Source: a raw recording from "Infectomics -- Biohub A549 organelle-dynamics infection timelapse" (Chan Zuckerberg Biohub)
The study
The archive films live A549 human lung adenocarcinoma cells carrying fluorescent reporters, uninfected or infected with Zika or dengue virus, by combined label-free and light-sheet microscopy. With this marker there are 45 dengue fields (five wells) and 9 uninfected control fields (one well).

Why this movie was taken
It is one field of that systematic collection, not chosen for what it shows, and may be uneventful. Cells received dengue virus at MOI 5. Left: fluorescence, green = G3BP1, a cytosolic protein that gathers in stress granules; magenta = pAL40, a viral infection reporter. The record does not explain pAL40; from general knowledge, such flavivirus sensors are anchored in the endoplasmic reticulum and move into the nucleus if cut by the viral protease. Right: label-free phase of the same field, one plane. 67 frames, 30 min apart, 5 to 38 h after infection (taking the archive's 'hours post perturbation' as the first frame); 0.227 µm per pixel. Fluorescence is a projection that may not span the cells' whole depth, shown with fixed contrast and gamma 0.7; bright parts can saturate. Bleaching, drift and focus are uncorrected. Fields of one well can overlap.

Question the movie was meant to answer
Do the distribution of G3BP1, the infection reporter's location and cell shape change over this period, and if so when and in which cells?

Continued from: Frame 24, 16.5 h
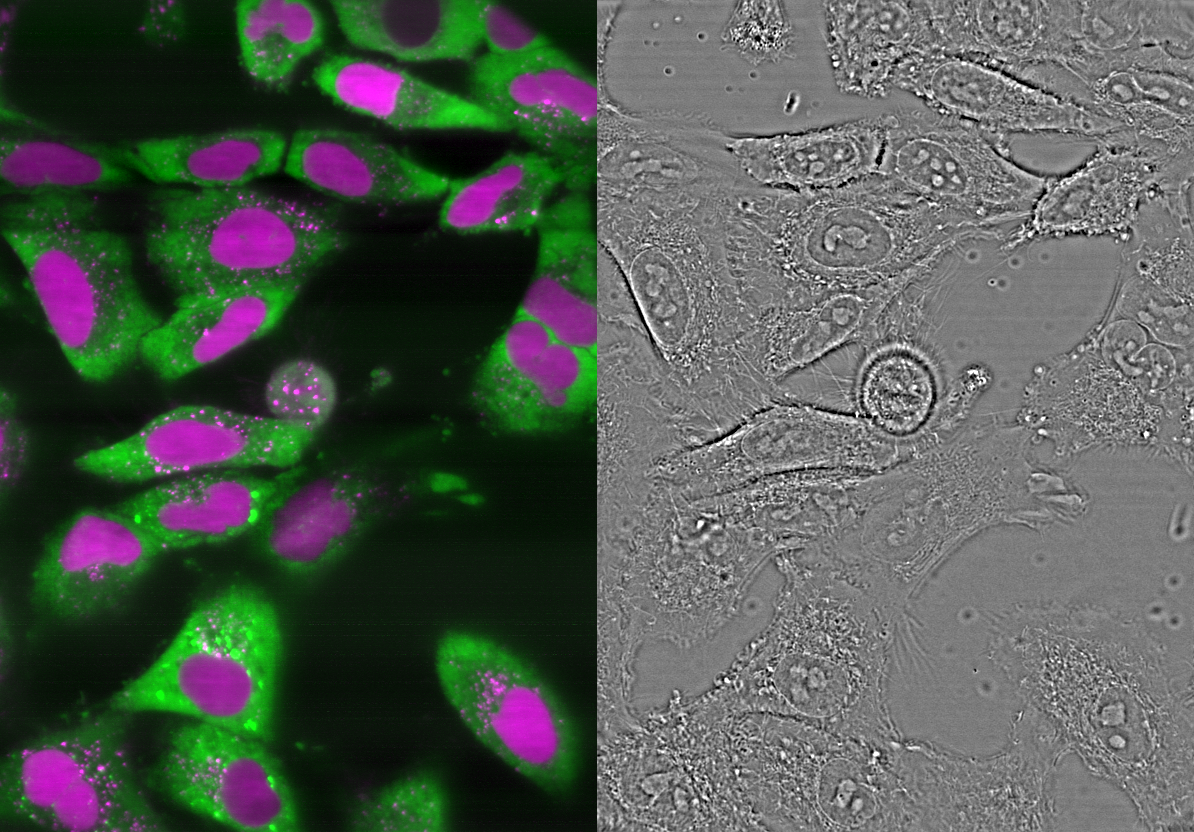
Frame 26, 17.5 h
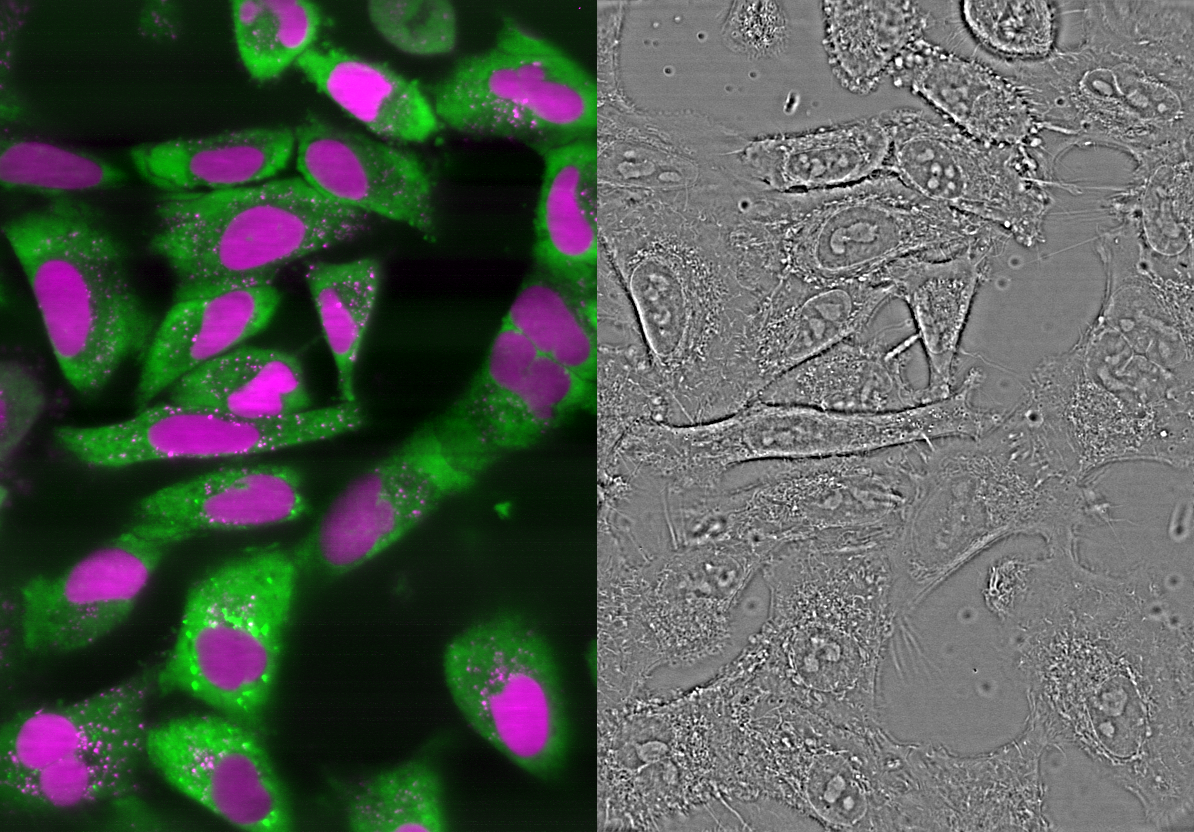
The rounded sensor-positive cell completes division, removing the doubt about death I raised at 16.5 h. By 17 h it is two daughters with pAL40 gathering in their nuclei, and by 17.5 h both have flattened with bright nuclei, still joined by what is probably a thin intercellular bridge. Recovery within an hour again fits import of an existing soluble pool rather than new cleavage.

The upper cell with the dark nucleus now rounds up between 17 and 17.5 h, and the dark nuclear area fills in as its contents mix, probably through envelope breakdown. Its daughters may show whether it held any import-competent pAL40. Another cell, at the left edge, is rounded on retraction fibres at 17 h, so it probably also divides.

G3BP1 foci persist in the triangular cell, now for two hours, and in the cell beneath it. In the separated neighbour they shrink to a few bright dots, then nearly vanish, so condensation there was reversible. No field-wide stress-granule response follows.

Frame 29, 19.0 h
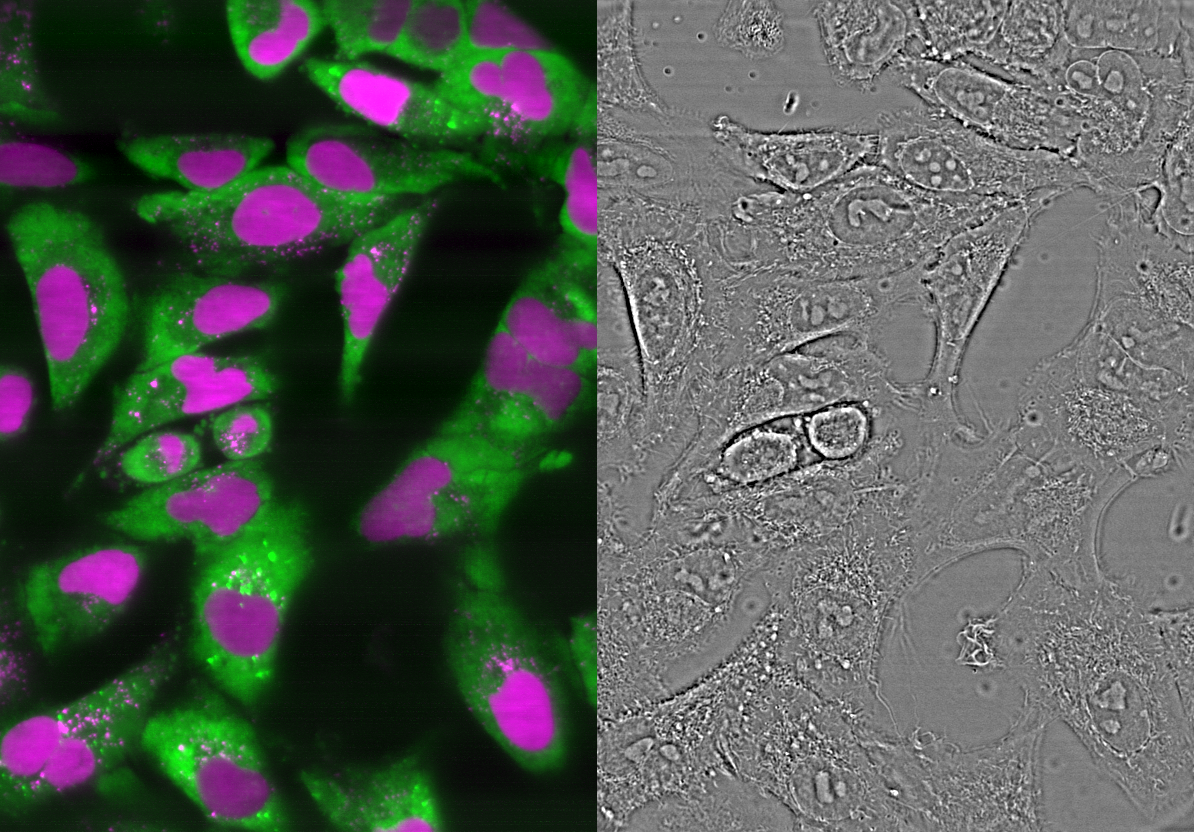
The upper cell answers the question its division posed: it held little pAL40 able to enter nuclei. By 18 h it is two blebbing daughters, and at 19 h, as they flatten, their nuclei are still dark to faint. Mitosis alone therefore does not fill nuclei with this reporter. The rapid refilling elsewhere must reflect a mobile pool already made, probably protease-cut sensor.

The elongated cell between the older daughters shows the contrast. It is spread with a bright nucleus at 18 h, a sphere with mixed contents and surviving puncta at 18.5 h, and two rounded daughters already regaining nuclear pAL40 at 19 h. The left-edge cell probably divided too, as a bright nucleus reappears there.

G3BP1 foci persist in the triangular cell, now for 3.5 h, although its nuclear pAL40 is only moderate, so condensation does not simply follow sensor signal. Foci also remain in the cell beneath, while dots in the large cell to their right at 18 h are gone by 18.5 h.

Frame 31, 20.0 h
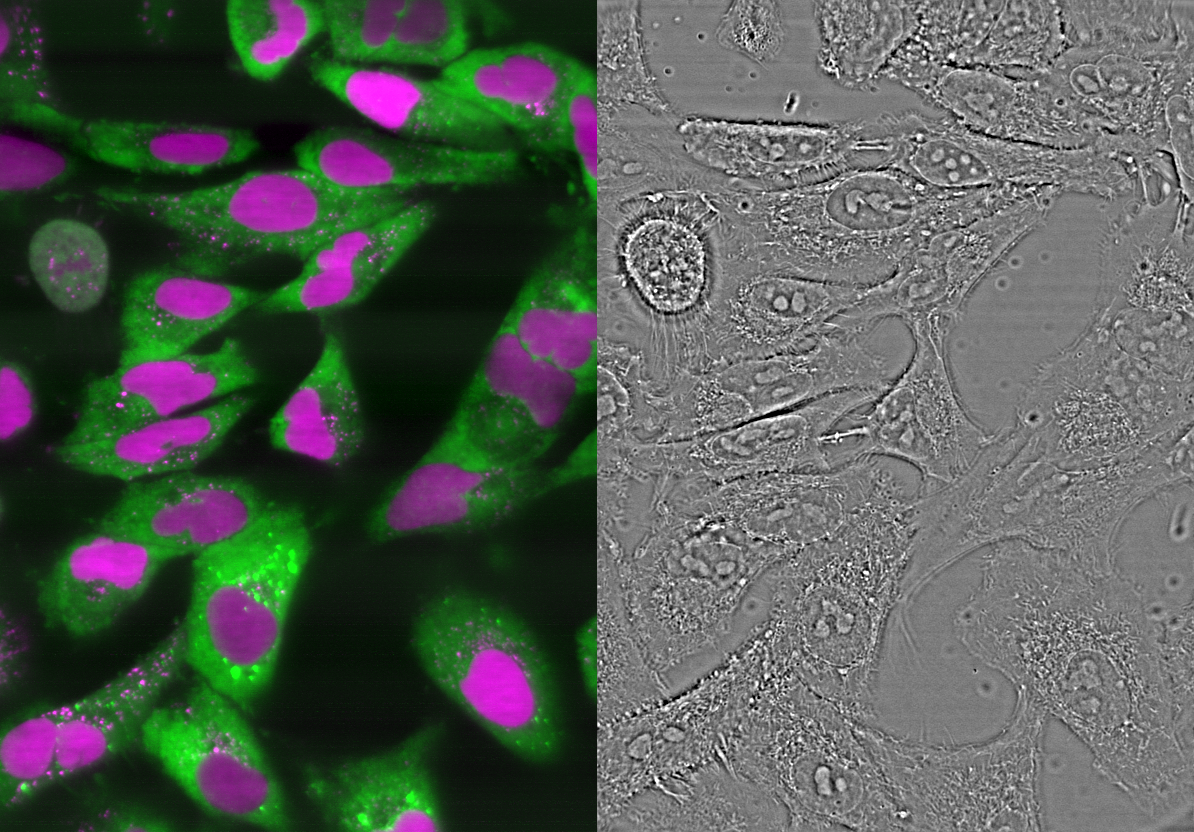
Another strongly sensor-positive cell, the broad one at the left of the central group, enters mitosis. Its nucleus dims and indents at 19.5 h, and by 20 h the cell is a sphere on radiating retraction fibres, with soluble pAL40 and G3BP1 mixed as envelope breakdown would allow. pAL40 puncta survive, and a darker central zone may be condensed chromosomes. Its overall dimness may partly reflect rounding out of the imaged depth.

The newest daughters refill their nuclei within half an hour and spread. One then moves away from its sister, which again fits re-import of an existing pool. By contrast, the upper cell's two daughters gain only weak nuclear pAL40 over the hour, so I should soften "held little": their pool is small or slowly made, perhaps reflecting late or low infection.

G3BP1 foci persist in the triangular cell, now for 4.5 h, though fewer and coarser above its nucleus. Bright patches also gather beside the nucleus of the lowest cell, but these need to last. Most cells, including the new daughters, keep G3BP1 mainly diffuse.

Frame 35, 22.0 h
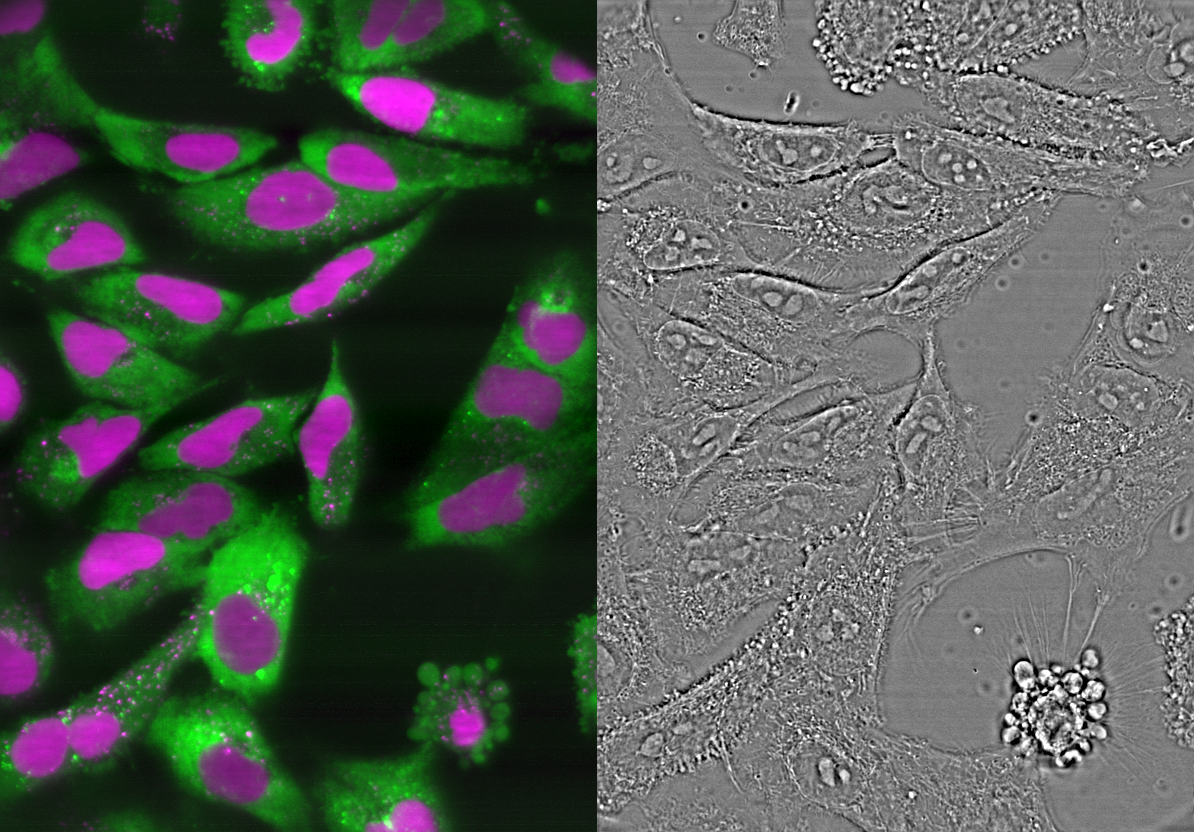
The first convincing cell death now appears, in the large sensor-positive cell to the right of the triangular one. It is still spread at 21.5 h; by 22 h it has collapsed into a cluster of large blebs on retraction fibres. Unlike the mitotic cells, it keeps pAL40 in a small, shrunken nucleus, which favours apoptosis over division. Its G3BP1 stayed mostly diffuse beforehand, so obvious stress granules did not precede collapse. Dengue is a plausible cause, but a single death without the control cannot show it. The top cell with the crescent, sensor-filled nucleus also blebs increasingly, though blebbing has reversed before.

The sphere seen at 20 h divides by 20.5 h; its daughters already have pAL40 returning to their nuclei, and fill and spread by 21 h. Infection still has not blocked mitosis.

G3BP1 foci in the triangular cell persist, now for 6.5 h, but look less distinct. Small G3BP1 dots in the broad central cell at 21 to 21.5 h mostly fade by 22 h, so any condensation there is brief.

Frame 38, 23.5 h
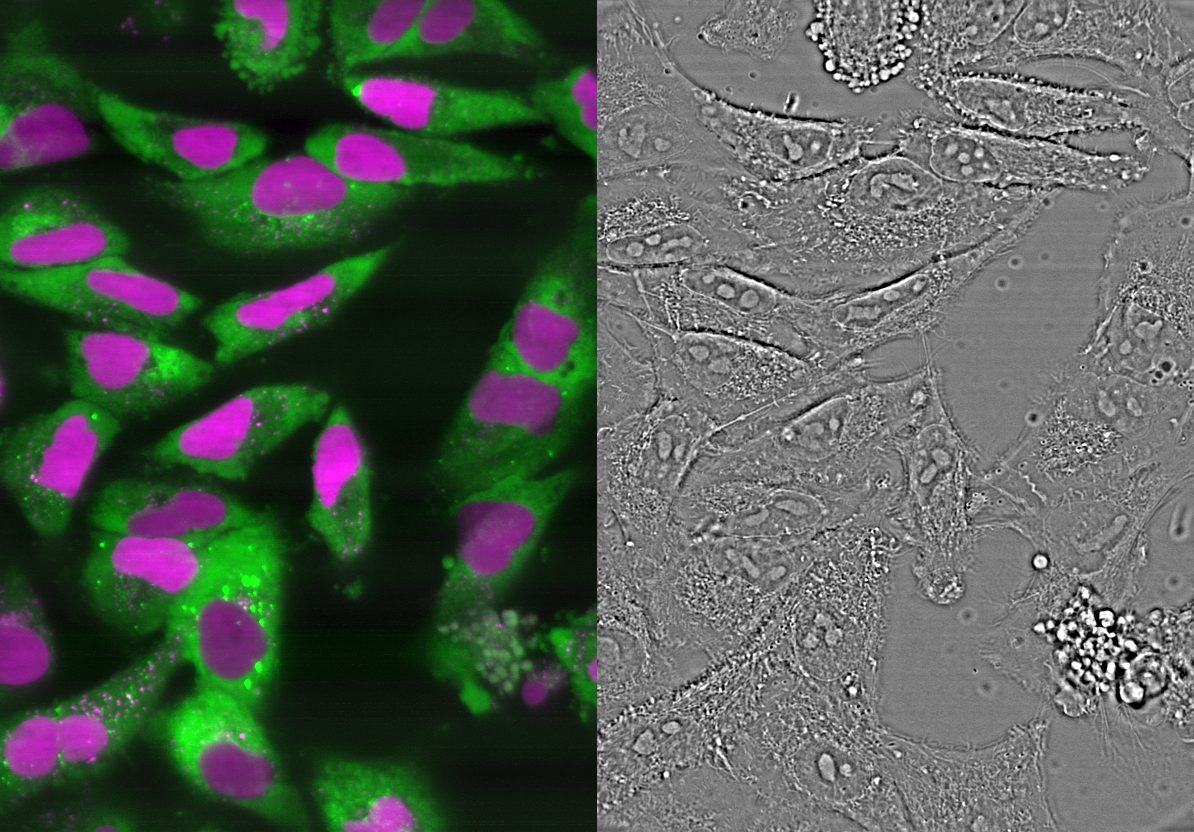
The collapsed cell now breaks apart, supporting apoptosis rather than reversible blebbing. Its compact pAL40-positive nucleus separates into unequal bodies by 22.5 h while vesicles detach. By 23 h many fragments carry both G3BP1 and pAL40, as loss of compartments would allow, and G3BP1-containing spheres lie free among the neighbours. By 23.5 h the debris lies against or over the cell above; whether that cell is engulfing it cannot be told. The top blebbing cell keeps its crescent nucleus without collapsing, so blebbing alone still does not predict death.

G3BP1 foci in the triangular cell sharpen into bright, coarse bodies, so the loss of distinctness I noted at 22 h was not dissolution. After 8 h they look unusually durable for stress granules; persistent stress or reporter aggregates could explain that. Smaller dots appear in or over the neighbouring bright-nucleus cell at 23 h, and a G3BP1 patch brightens beside the nucleus of a cell higher up. Both must persist. No new mitotic rounding is visible.

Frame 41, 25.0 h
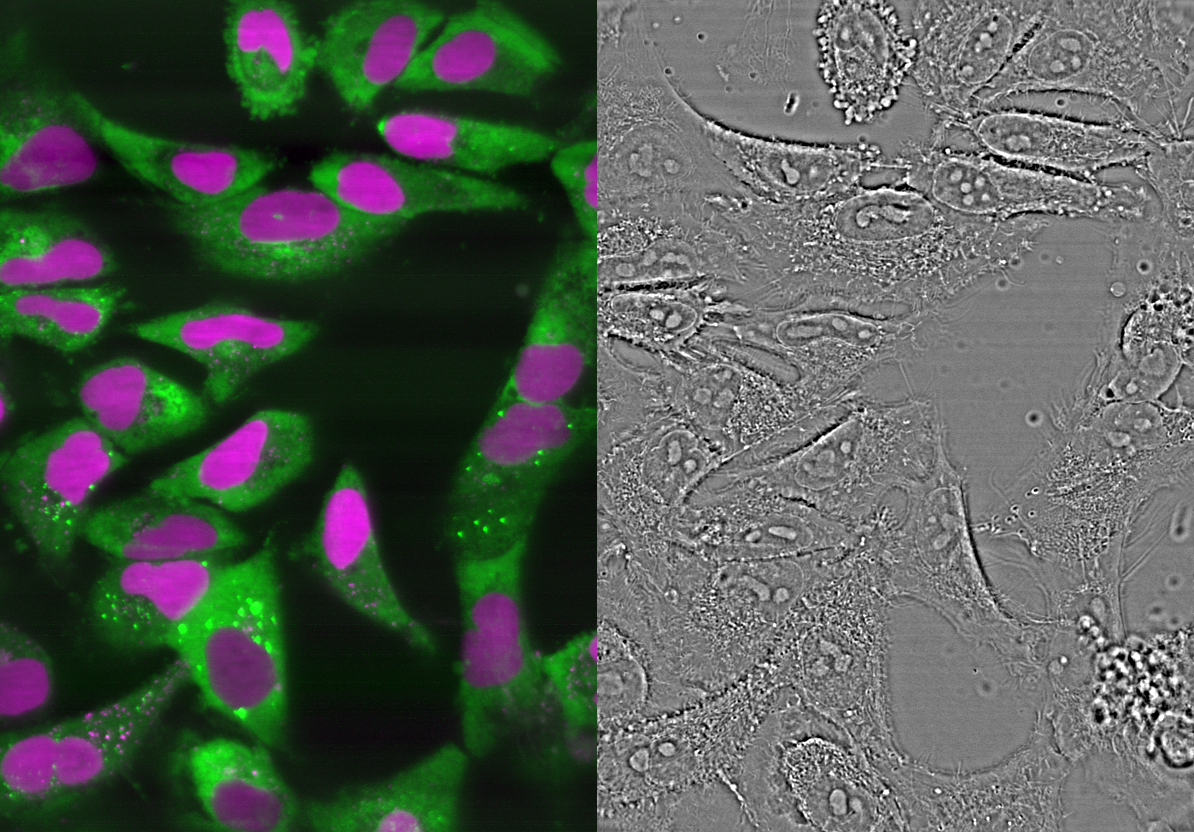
G3BP1 condensation is no longer confined mainly to the triangular cell. The bright-nucleus neighbour goes from a few doubtful dots to many discrete foci on the far side of its nucleus by 24.5 to 25 h, so they do not simply spill over from the triangular cell. The lower cell of the pair bordering the gap develops bright foci between 24 and 25 h, and a cell at the left keeps a growing cluster. These fit stress granules forming asynchronously, perhaps as viral RNA triggers PKR. Their cells differ in nuclear pAL40, so condensation still does not track the sensor. The triangular cell's coarse bodies have lasted about 9.5 h. The G3BP1 patch in the higher cell also persists, but as a perinuclear meshwork rather than separate granules.

The two daughters of the once dark upper cell have meanwhile filled their nuclei with pAL40, gradually and without dividing again, and at 25 h match many neighbours. This slow gain contrasts with the half-hour refilling in other daughters and fits sensor being cut late, as a delayed infection would produce.

The dead cell's fragments lose fluorescence while remaining in phase, suggesting protein leakage or degradation, although depth could contribute. A left-edge cell contracts and blebs at 25 h, its nucleus still filled; its fate is open.

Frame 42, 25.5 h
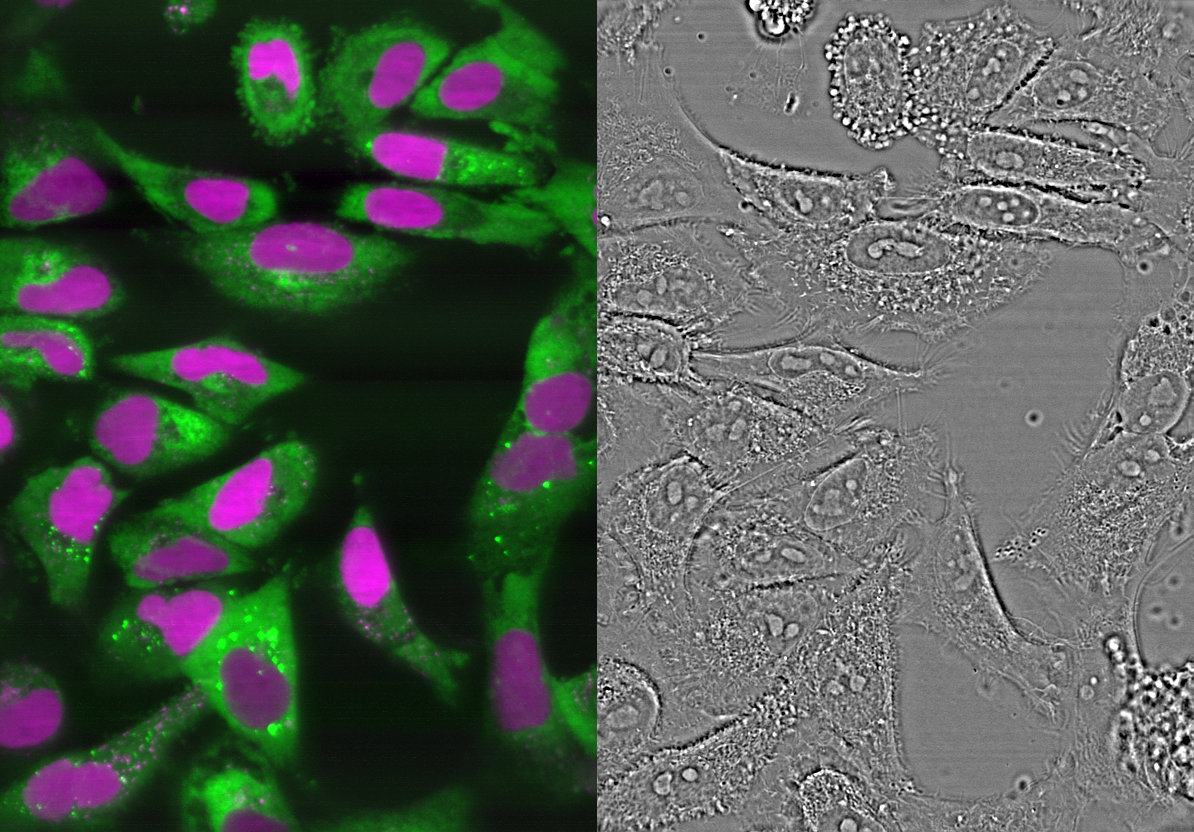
The G3BP1 condensates mostly hold for another half hour rather than spreading quickly. The triangular cell keeps its coarse bodies, now for about 10 h, and the left-hand cell keeps its cluster below the nucleus. Foci in the bright-nucleus neighbour and the gap-bordering cell survive but look fewer or dimmer, through partial dissolution or a change in imaged depth. New grainy G3BP1 spots appear beside the bright nucleus of an elongated upper cell and must persist to count.

The higher cell's perinuclear G3BP1 meshwork endures, with weaker patches beside other nuclei. This might reflect cytosol around virus-remodelled ER, but thicker cytoplasm would look similar.

The contracting left-edge cell draws in further, its nucleus bending into a narrow band with small G3BP1 foci near the cell margin. It keeps its nuclear pAL40 and has not fragmented, so death is not established. The blebbing crescent-nucleus cell also remains intact.

